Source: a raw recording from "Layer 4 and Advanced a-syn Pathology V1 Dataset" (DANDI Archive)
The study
Alpha-synuclein preformed fibrils, which seed Lewy-like aggregates, were injected into mouse primary visual cortex (V1). Neuronal calcium was then imaged in vivo, in layer 4 at 3-6 months and in a different mouse line at an advanced stage of pathology.

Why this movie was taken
It is one of many recordings collected to follow V1 activity after injection, and was not chosen for its content. Live Scnn1a-Cre:GCaMP8s mouse 1805, 4 months after injection; the file does not say whether it received fibrils or was a control. Two-photon imaging of GCaMP8s, targeted mainly to layer 4 excitatory neurons; it brightens when they fire and does not label aggregates. The run is labelled DG, read as drifting gratings; stimulus times are not stored. Left: fluorescence. Right: dF/F in the same field against each pixel's 30th percentile in this clip, black 0% to white +123%; fine speckle is noise and embossed edges are tissue motion. Raw rate 10 Hz, 4 frames averaged (0.4 s per movie frame), 59.6 s, an excerpt (raw frames 573-1172 of 1500). Frames were rigidly aligned, smoothed and resized to 320 px; bleaching was not corrected. Spatial scale not recorded; orientation may be rotated or mirrored.

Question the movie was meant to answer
Which labelled cells, if any, change in calcium signal during this visual stimulation run, when, and how are any changes distributed across the field and in time?

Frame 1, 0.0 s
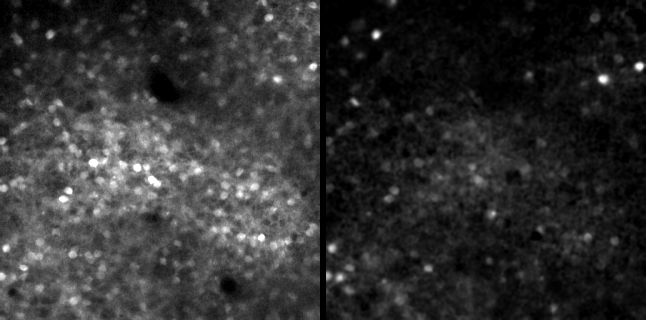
This is a living patch of mouse visual cortex, in which GCaMP8s reports calcium mainly in layer 4 excitatory neurons. These cells take visual input from the thalamus and pass it on, largely to layer 2/3. When one spikes, calcium enters through voltage-gated channels and the indicator brightens, then dims over some hundreds of milliseconds as calcium is cleared, so each 0.4 s frame blends several spikes. In mouse V1, neighbouring neurons often prefer different orientations, so gratings should recruit scattered cells rather than patches. The run probes that recruitment in tissue that may or may not carry seeded alpha-synuclein.

At the start, activity is sparse. A handful of somata stand far above their own baselines, including two near one margin and a small group at the opposite margin, while most neurons sit close to rest. The densely labelled band of somata and neuropil is bright in raw fluorescence but only weakly raised in dF/F, so its brightness mostly reflects indicator level, focal depth or resting calcium rather than firing now. Unlabelled dark gaps are probably blood vessels. Whether a grating is on is unknown, so these active cells could be visually driven or spontaneously active.

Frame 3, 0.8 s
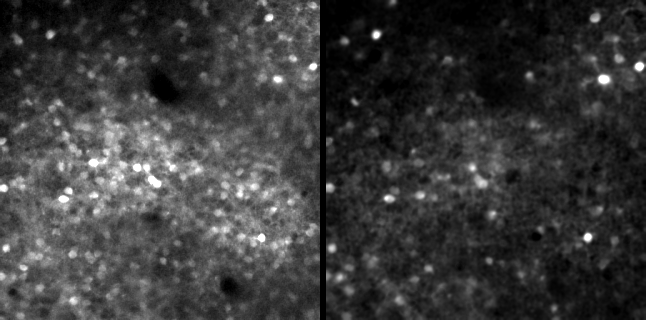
Layer 4 activity swells within a second: more neurons begin firing while those already active keep going, and the diffuse neuropil signal rises across the field with them. Inside the densely labelled band, a few separate somata climb clearly above baseline, some by 0.4 s and others between 0.4 and 0.8 s, as does one at the band's far end, which reaches the top of the range. Typical dF/F across the field goes from about 9% to 16%, so summed synaptic input and firing are probably increasing around these cells too. The strong somatic recruitment stays scattered, which fits mixed orientation preferences among neighbours, but a spontaneous or arousal-linked rise would look similar without stimulus times.

The persistently bright pair near one margin stays at the top of the dF/F range, which suggests sustained spiking rather than one decaying transient. Several neurons around it rise too, and thin processes beside one of the pair become visible, probably dendrites carrying calcium from back-propagating spikes or synaptic input. The small group at the opposite margin partly dims, so the field is not rising uniformly, which argues against a global brightness shift.

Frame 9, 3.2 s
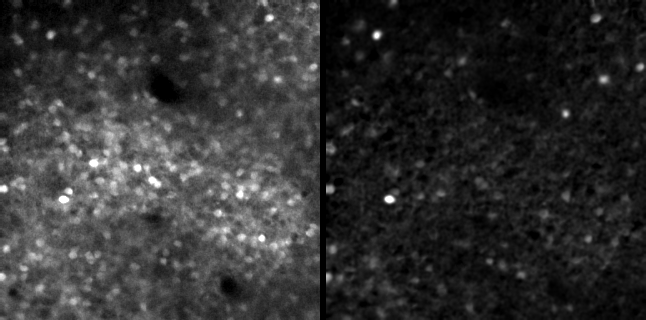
The layer 4 wave first grows to its peak at 1.6 s and then winds down, with different neurons leaving at different times. Neuropil signal climbs to about 20% dF/F across the field at 1.6 s, remains high to 2.8 s and falls by 3.2 s, so summed synaptic input and firing probably followed the same course. Lateral motion texture around 2.0 s adds bright and dark edges but does not explain the raised level.

The pair near the margin loses its maximal signal between about 1.6 and 2.4 s but is still clearly raised at 3.2 s, so its firing has probably slowed while calcium is cleared. One central band soma is already falling by 1.2 s and its neighbour fades over the next second, while the far-end neuron drops mainly after 1.6 s.

The decline is not shared by all. One soma in the dense band keeps climbing, reaches the top of the range by 2.0 s and is still there at 3.2 s, so it is probably still spiking. Others take brief turns: one peaks near 1.6 s below the band, another near 2.0 s beside the central cluster, and a previously quiet neuron switches on at 2.8 s. A grating ending or changing direction could produce this turnover, but so could waning arousal.

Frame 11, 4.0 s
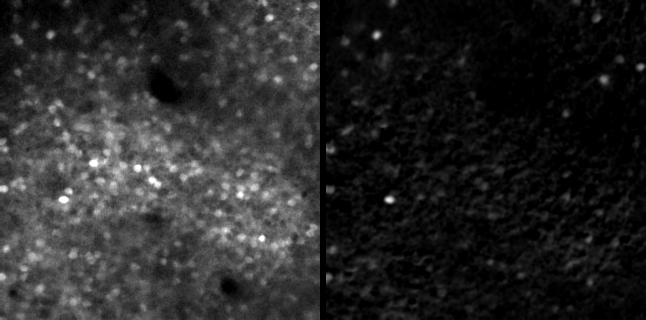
The layer 4 population continues to quieten, leaving only a few neurons clearly above baseline. An isolated soma outside the dense band, the one that switched on at 2.8 s, roughly halves its signal between 3.2 and 3.6 s and is faint by 4.0 s. That quick fall fits a short burst followed by calcium clearance, with little further spiking. The long-active soma in the band stays near the top of the range at 3.6 s and weakens only by 4.0 s, so its firing has probably begun to slow.

In the small group near one margin, two neurons lose about a third of their signal and a third loses about half. All remain raised, and so gradual a fall over 0.8 s suggests that some spiking continues while calcium is cleared. Diffuse neuropil signal also sinks, consistent with less summed activity in dendrites and axons. However, embossed texture across the band at 4.0 s indicates tissue motion, and a focal shift could exaggerate this loss. The staggered decline still cannot distinguish a stimulus gap from waning arousal.

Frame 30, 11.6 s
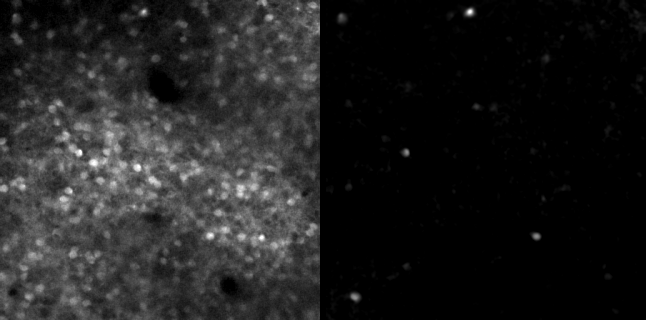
Layer 4 activity falls to a low point at about 8.0-9.2 s, then a different small set of neurons takes over during a brief wave. The long-active soma in the dense band fades gradually, still clear at 6.4 s and nearly at baseline by 9.2 s. That is slower than the usual GCaMP8s decay, so its spiking probably tapered off, though a large calcium load could also clear slowly. Another neuron is active from about 6.0 to 7.2 s. The diffuse signal is nearly gone by 5.2 s; blur at 4.4-4.8 s shows that focus also slipped then.

One neuron near a margin switches on by 8.8 s and is still bright at 11.6 s, suggesting sustained or repeated spiking. A band soma and one near the opposite margin begin rising by 10.4 s, and a second band soma follows at 10.8 s and peaks at 11.2 s. None was among the brightest cells at 4.0 s. Neuropil brightens with them at 10.8-11.2 s and is lost again by 11.6 s, so these neurons probably joined during a short rise in summed input and some kept their calcium after it. A new grating direction could select such a scattered set, but spontaneous firing could too.

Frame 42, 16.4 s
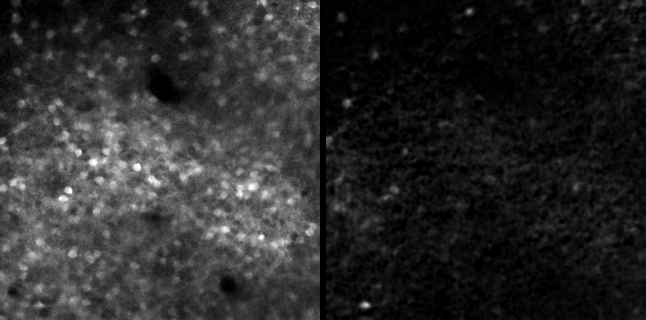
Several layer 4 neurons pause and then fire again together, before the set turns over once more. Two band somata well apart, both active at 11.6 s, dim by 12.4-13.2 s, jump again at 13.6 s, stay bright to about 14.8 s and then fade by 16.4 s. The marginal neuron follows a weaker version of this course. Renewed spiking is the likely cause, because clearance alone could not restore the signal. A third band soma, close to silent before, jumps in the same 13.6 s frame as neuropil brightens briefly. This shared onset suggests common input, either a visual drive or a spontaneous network event.

Their durations differ: the third soma stays moderately raised through 16.4 s, after the other two have faded. At the opposite margin one neuron fades by 13.2 s as its neighbour strengthens, becoming the brightest cell by 16.4 s. This mix argues against a simple brightness artefact.

Diffuse signal also rises at 15.6 and 16.4 s with a dip between. A small sideways shift embosses the later frame, but such a shift adds bright and dark edges in equal measure rather than lifting the whole level, and quiet somata keep their contrast. A modest real rise in neuropil activity is therefore likely.

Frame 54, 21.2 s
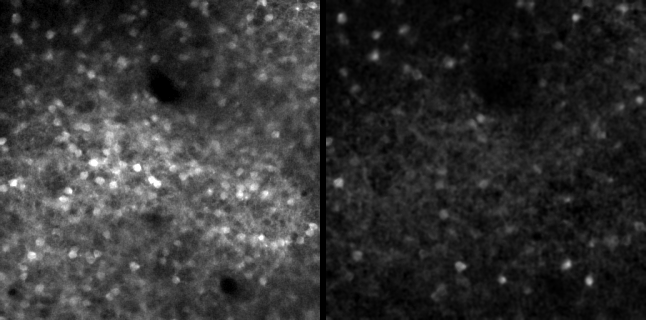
A broader set of layer 4 neurons now becomes active after a lull, and the diffuse signal rises with them. A first, smaller wave peaks around 18.0 s, when several scattered somata and the neuropil brighten, then ebbs to a quiet point at 19.2-19.6 s. By 20.4-21.2 s many separate neurons are raised, mostly outside the dense band. One near a margin peaks at 20.4 s and is already dimmer at 21.2 s. Another, active at 18.0 s and much weaker at 19.6 s, brightens again, so it probably resumed spiking.

Other cells run against this trend. The brightest neuron at 16.4 s fades by 19.6 s, and a band soma still active at 19.6 s is lost by 20.4 s, as expected if different inputs select different cells.

The neuropil rise is still building at 21.2 s, when it is about twice that at 16.4 s. Motion texture is weak, quiet somata keep their contrast and the large vessel stays dark, fitting more summed dendritic and axonal activity. A new grating or an arousal-linked rise could each cause this recruitment.

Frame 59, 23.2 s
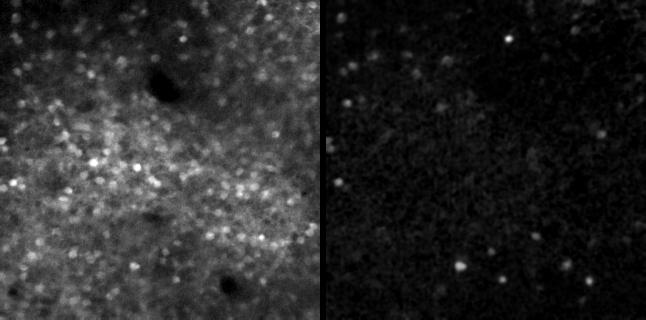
The broad wave of layer 4 activity reaches its peak at about 22.0 s and then breaks up, leaving a few strongly active neurons. Neuropil signal climbs to about 15% dF/F across the field at 22.0 s, with some thirty somata standing out from it, stays high through 22.8 s and drops sharply by 23.2 s. This fits a rise and then a fall in summed input and firing.

Beyond the dense band, a loose group of somata stays active together. The brightest climbs from 21.2 s to near the top of the range at 22.0-22.8 s, too long for one brief transient, so it probably kept spiking. A smaller neighbour peaks at 22.0 s and then fades, as a short burst would. A marginal soma is strongest at about 21.6-22.4 s, then weakens. A previously quiet neuron on the sparse side of the large vessel switches on abruptly at 22.8 s and remains bright, suggesting a burst.

Because most active somata also dim together in the last frame, a small focal shift may exaggerate that drop. The late-starting neuron argues against simple shutdown, but a grating change remains unproven.

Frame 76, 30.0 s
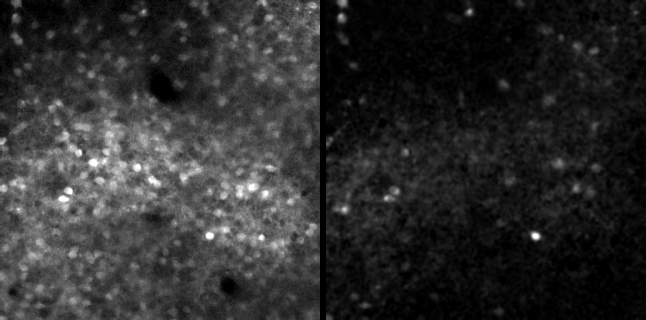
Layer 4 activity falls to a low point at 24.8-25.2 s and then rebuilds in a different set of neurons, eventually with the dense band taking part. The loose group beyond the band fades by 24.4 s and is weak by 25.2 s, as is the late-starting neuron by the large vessel. Because this loss lasts, the drop at 23.2 s was probably a real decline in firing more than a focal shift.

A short wave follows at 25.6-26.0 s, with neuropil brightest on the side beyond the band. A neuron near a margin peaks at 25.6 s, another at a corner of the field jumps at 26.0 s, and two close somata beyond the band are strongest at 26.0-26.4 s but weak by 27.6 s, as short bursts would be. One soma at the band's edge instead begins rising at 25.6 s and climbs in steps, through a second lull at 27.6-28.0 s, to near the top of the range at 30.0 s, so its spiking probably intensified.

By 30.0 s two touching band somata are active, one having risen by 28.8 s and its neighbour at 29.6 s, while band neuropil brightens and the vessels stay dark. This suggests rising summed input and firing, from a new grating or arousal.

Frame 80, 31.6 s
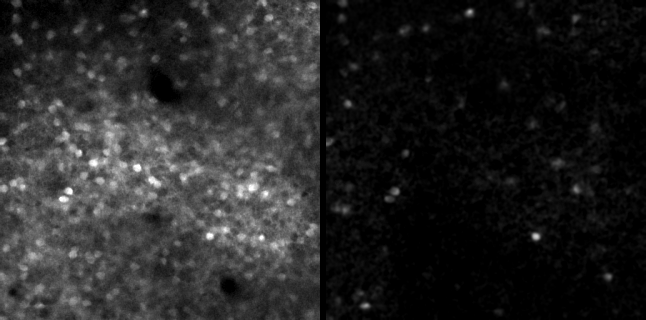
The layer 4 wave that built up by 30.0 s holds to 31.2 s and then collapses, as firing shifts from band neurons toward scattered cells outside the band. One band soma, already raised at 29.6 s, peaks at 30.4 s, holds to 30.8 s and fades by 31.6 s, like a short burst followed by calcium clearance. The touching pair stays raised to 31.2 s and then weakens, one neuron more than the other, so adjacent cells are not simply following one shared signal. The strongest soma, at the band's edge, stays near the top of the range to 31.2 s, so it was probably still spiking.

Meanwhile a neuron near a margin rises from 30.4 s and peaks at 31.2 s, and another beyond the band appears at 31.2 s and strengthens at 31.6 s.

Neuropil ebbs at one end of the band while strengthening slightly at the other, so its field-wide level is steady until 31.2 s; it then drops sharply everywhere at 31.6 s as many somata dim. Quiet somata lose almost no contrast, so less summed input explains this better than a focal shift. The late-rising neuron argues against complete shutdown; a stimulus change remains unproven.

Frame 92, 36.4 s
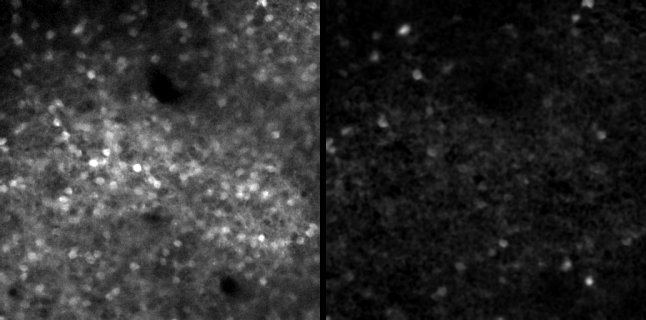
Layer 4 activity drops to a trough at 32.4 s, then a different set of neurons takes over and a broad rise begins at 36.4 s. The strong soma at the band's edge weakens by 32.4 s and is near baseline by about 33.6 s, and the other previously active band neurons fade with it. One neuron beyond the band stays raised through both frames, so input is not lost everywhere.

At 33.2 s neuropil brightens, most clearly toward one end of the band, as a marginal soma becomes strongly active. A thin process beside it is clearest at 34.0 s, probably a dendrite carrying calcium from back-propagating spikes or synaptic input. A compact body on its line peaks at 34.4 s and then shows the process tapering away from it, so it is probably a second soma and the process may belong to it. One sparse-side neuron stays bright from 33.2 s to 36.4 s, suggesting sustained spiking.

Neuropil is almost gone at 35.6-36.0 s, yet a neuron near the smaller vessel strengthens from 34.8 s. At 36.4 s neuropil rises abruptly across the field while quiet somata keep their contrast, and several scattered cells stand out. This suggests that a few neurons were already driven before summed input rose, whether by gratings or spontaneously.

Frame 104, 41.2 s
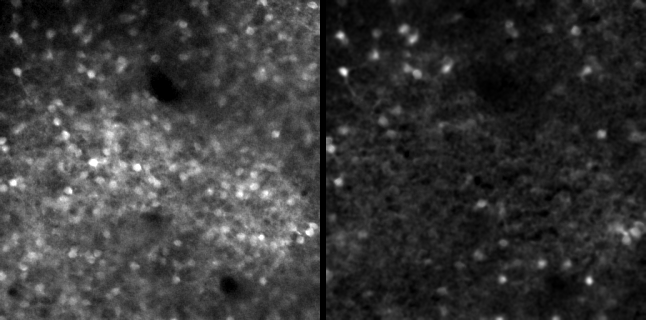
Layer 4 activity stays in a broad wave that builds to 38.4-38.8 s, dips at 40.4 s and then rises even higher by 41.2 s. Neuropil is raised from 36.4 s and strengthens to 38.8 s, when some forty somata stand out from it, and it ebbs only slightly before a one-frame fall at 40.4 s. Motion texture clouds individual processes at 38.0 s but cannot account for the lasting rise, so summed input and firing probably stayed high. One soma near the large vessel peaks at 38.8 s and is lost by 40.4 s, like a short burst.

Many neurons remain active through the dip. Two close somata at the band's edge weaken only by 41.2 s, and a cluster at the band's far end is prominent by 40.0-40.4 s. The neuron near the smaller vessel is near the top of the range at 38.4-39.2 s and still bright at 41.2 s, suggesting sustained spiking.

At 41.2 s neuropil reaches about 14% dF/F, above its level at 38.8 s, and another marginal soma becomes strongly active with a thin process running from it toward the band. Its position differs from that of the marginal soma seen at 34.0 s, so this is a different neuron, probably with its own dendrite. A returning grating or recurrent spontaneous drive could underlie the renewed wave.

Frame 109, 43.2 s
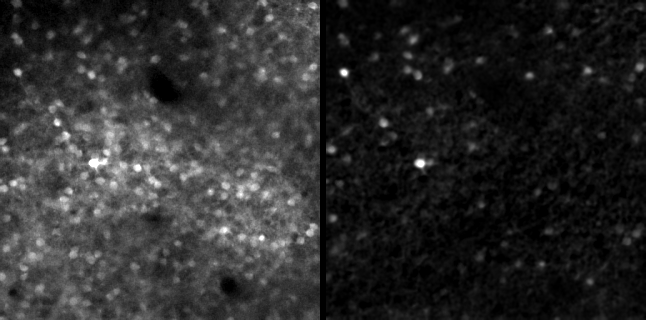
The renewed layer 4 wave stays broad to 42.8 s, and within it one neuron begins to fire intensely. Neuropil remains high across the field, near 11-13% dF/F, with 30 or more somata standing out, then halves at 43.2 s. Motion texture at 41.6-42.4 s blurs detail, but quiet somata keep their contrast, so a focal shift does not explain the high level and summed input was probably sustained.

A soma in the dense band, already bright in raw fluorescence but near its own baseline, jumps to the top of the dF/F range between 42.0 and 42.4 s and holds there to 43.2 s. This suggests a strong burst, probably with continued spiking, although saturation hides its exact course. A short process beside it brightens too, probably a proximal dendrite. The dimmer adjacent signal could be a second neuron or spillover.

The marginal soma stays strongly active, and its process is clearest at 42.4-42.8 s before fading. A compact body at the far end of that line peaks at 42.8 s and persists; its round outline, and its place at the band-edge soma active around 39-40 s, mark it as a separate neuron. Meanwhile the cluster at the band's far end fades. Neuropil is raised most around the bursting cell at 42.4-42.8 s, so local input may add to the wider wave. A grating or spontaneous drive could cause this.

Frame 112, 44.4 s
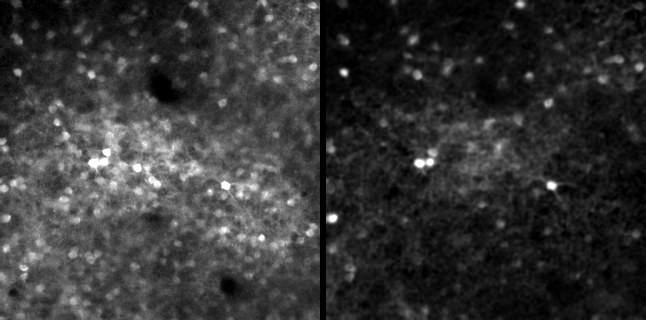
Layer 4 activity dips briefly at 43.6 s, then the dense band fires up in sequence within a wider wave. A quiet band soma jumps to near the top of the range by 44.0 s, with thin processes radiating from it. This suggests a strong burst, with dendritic calcium probably raised by back-propagating spikes, synaptic input or both. Its signal is still high at 44.4 s.

The intensely active band neuron remains bright, while the dim signal beside it strengthens at 44.0 s and becomes a distinct, very bright soma at 44.4 s. This settles the earlier doubt in favour of a second neuron, and a third soma touching them rises too. A marginal soma also jumps at 44.4 s, and the number of somata standing out nearly doubles across the field.

Neuropil rises everywhere, to about 12% dF/F, but by about three times as much in the band between the active cells, while the large vessel stays dark. Summed input and firing therefore probably rose widely, with a strong local focus. The compact soma near the earlier marginal neuron is weak. A new grating could recruit this set, but so could spontaneous drive.

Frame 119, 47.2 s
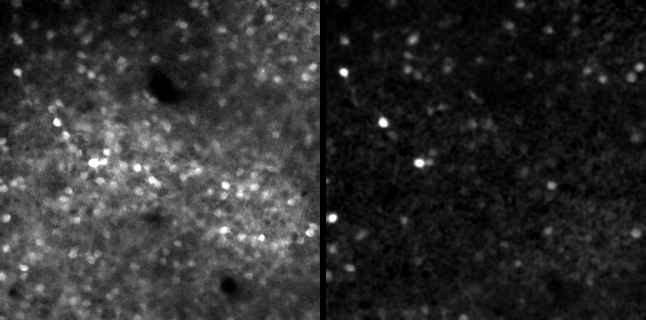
The wave that began in the band persists and spreads, even as the neurons that opened it change places. Neuropil is strongest between the active band cells at 44.4-45.2 s and weakens there, while the rest of the field strengthens until 46.8 s, when typical dF/F is about 15%. It then falls abruptly at 47.2 s. Quiet somata keep their contrast through the motion texture at 46.4 s, so this plateau probably reflects sustained summed input and firing.

The radiating band soma falls over 44.8-45.6 s, as expected if its burst ended and calcium was cleared, then partly recovers by 46.8 s, which implies some renewed spiking. In the touching trio, one neuron remains at the top of the range through 47.2 s. One neighbour fades mainly between 45.2 and 46.0 s and the other between 46.0 and 47.2 s. Their shared onset therefore did not produce shared duration, which suggests different inputs or excitability.

A new burst begins elsewhere. The compact soma near the still-active marginal neuron rises from 45.2 s and reaches the top by 46.0 s, with a course of its own. The thin process between the two lights up as well, though either cell could own it. A stimulus change or spontaneous drive could end the wave.

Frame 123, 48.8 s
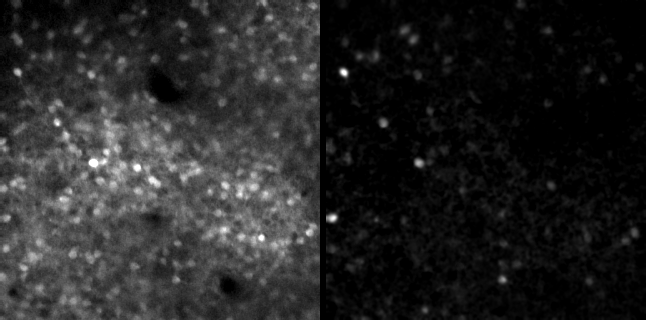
Layer 4 activity keeps waning as the strong bursts run down, interrupted by one brief wave centred on the far part of the band. Neuropil falls at 47.6 s, brightens again at 48.0 s, most toward the band's far half, and is low by 48.8 s, so summed input probably rose there for less than a second.

The compact soma, still at the top of the range at 47.6 s, fades stepwise to a modest signal by 48.8 s, and the last bright member of the touching trio declines over the same seconds. This gradual fall suggests tapering spiking plus calcium clearance. The marginal neuron active since 41.2 s stays bright, so its drive probably outlasts theirs, although the process leading from it has faded.

Near the band's far end, one neuron is already raised at 47.2 s and its close neighbour joins at 47.6 s; both weaken by 48.8 s. Another soma peaks at 48.0 s and soon fades. Their timing fits the brief local wave. A neuron beyond the band instead appears at 48.4 s and strengthens at 48.8 s, as neuropil falls, which suggests more selective input or spontaneous firing.

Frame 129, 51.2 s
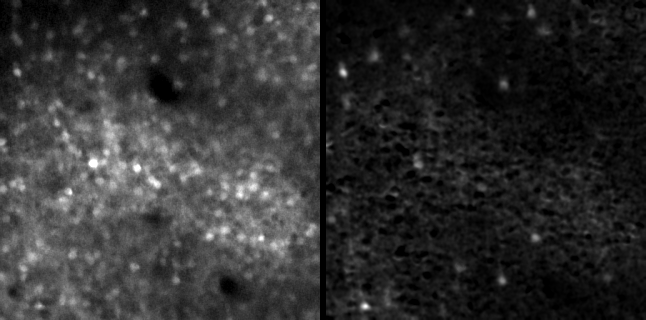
Layer 4 activity changes hands again while the imaging plane drifts. The earlier bursts run down: the compact soma is lost by about 50.0 s, a bright neuron at the nearby margin loses most of its signal by 49.6-50.0 s, and the touching trio's last active member is much weaker, so their spiking has probably slowed or stopped. The long-active marginal neuron stays at the top of the range to 50.8 s, suggesting sustained firing. Near it, two adjacent spots, probably somata, strengthen by 50.4-50.8 s. A neuron beside the large vessel also appears at 50.4 s.

Soma-shaped holes open across the band from 49.6 s and are most marked at 50.8 s, when bright but quiet somata lose about a fifth of their contrast. That marks a focal shift: cell bodies slip out of the plane and the tissue around them fills in. The band's diffuse rise at 50.4-51.2 s is therefore uncertain. The same shift may exaggerate the fading of earlier cells, and it could also bring new somata into view, so the cells that appear only around 50.4-50.8 s may be firing, moving into focus or both. Blur and embossing at 51.2 s confirm that the tissue moved.

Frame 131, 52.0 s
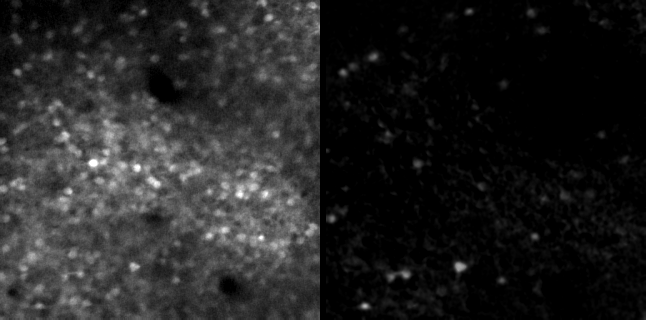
Layer 4 activity passes to another small set of neurons beyond the dense band, while several earlier participants run down. One soma there is only faintly raised at 51.2 s, strengthens by 51.6 s and stays bright at 52.0 s, with a short process beneath it that is probably a proximal dendrite. This suggests a burst with some continued spiking. Two close somata nearby stand out only at 52.0 s, joined by a faint bridge that could be a process or blurred overlap. Their near-simultaneous onset fits shared input, but one frame cannot show whether it lasts.

Meanwhile the neuron beside the large vessel fades quickly, as after a short burst or on leaving the focal plane, and a bright marginal neuron weakens but stays raised, so its spiking has probably slowed.

The diffuse signal sinks to near zero by 52.0 s although quiet somata have regained only part of their contrast. The return of focus therefore does not fully explain the fall, and neuropil activity probably dropped as well. The new somata brighten against it, so selective firing explains them better than a broad wave, whether grating-driven or spontaneous.

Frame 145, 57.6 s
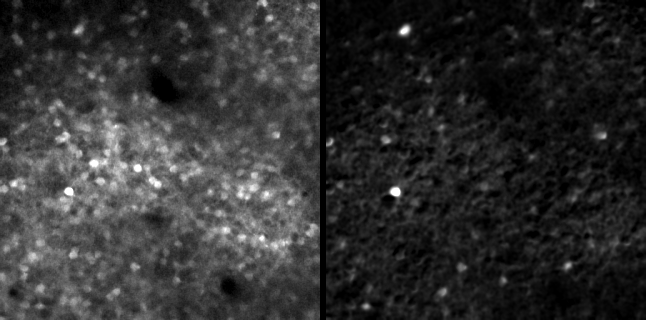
Layer 4 activity falls to its lowest level of the clip so far, and then one dense-band neuron begins a long, strong burst. The two close somata beyond the band are mostly lost by 52.8 s, so their joint activation was brief. Their brighter neighbour fades more gradually, and neuropil is minimal at 52.8-53.6 s, consistent with little summed input.

The band neuron, not visibly active at 53.6 s, is raised at 54.0 s, nears the top of the range by 54.4 s and, after a slight dip at 56.4 s, is at the top again at 57.6 s. That outlasts a single GCaMP8s transient, so it probably kept spiking. A marginal neuron surges in step with it, from 54.0 to 55.2 s, and then declines, which implies renewed firing. Band neuropil rises briefly at 54.4-54.8 s, so a short wave of input probably recruited both cells, whether grating-driven or spontaneous.

A sparse-side soma, faint at 55.6 s, is strong by 56.8 s and stays so, as a soma beyond the band begins to rise. Neuropil brightens across the field from 56.8 to 57.6 s. The last frame is embossed and shifted sideways, but quiet somata keep their full contrast, so a real rise in summed input is more likely than a focal change.

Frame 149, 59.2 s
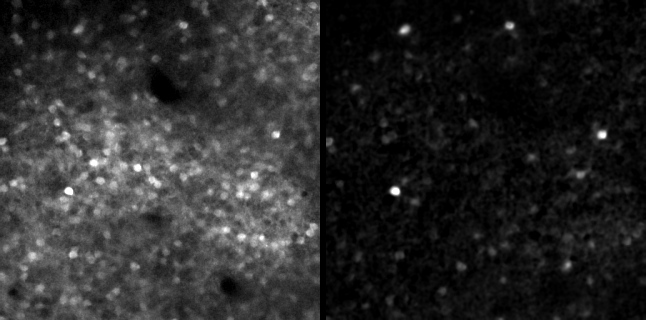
Strong layer 4 firing stays confined to a few scattered neurons as the diffuse signal falls. The band neuron remains at or near the top of the dF/F range, now for more than 4 s, so it is probably still spiking, though saturation hides any change in rate. A faint streak beside it, clearest at 58.8 s and weaker at 59.2 s, could be a proximal dendrite carrying calcium.

Beyond the band, one soma brightens steadily from 57.6 s and is close to the top of the range by 58.8-59.2 s, a build-up that suggests repeated spiking. The sparse-side soma weakens only slightly. Two others stand out at 59.2 s: a soma far across the sparse side that jumps abruptly, and a dimmer one near the band's far end; one frame cannot show whether they last.

Neuropil falls by about a third at 58.0 s and declines slowly after that. Focus is steady over these frames, so the wave of summed input that peaked at 57.6 s has probably waned. New somata brightening against this fall fit selective drive, either grating-evoked or spontaneous.

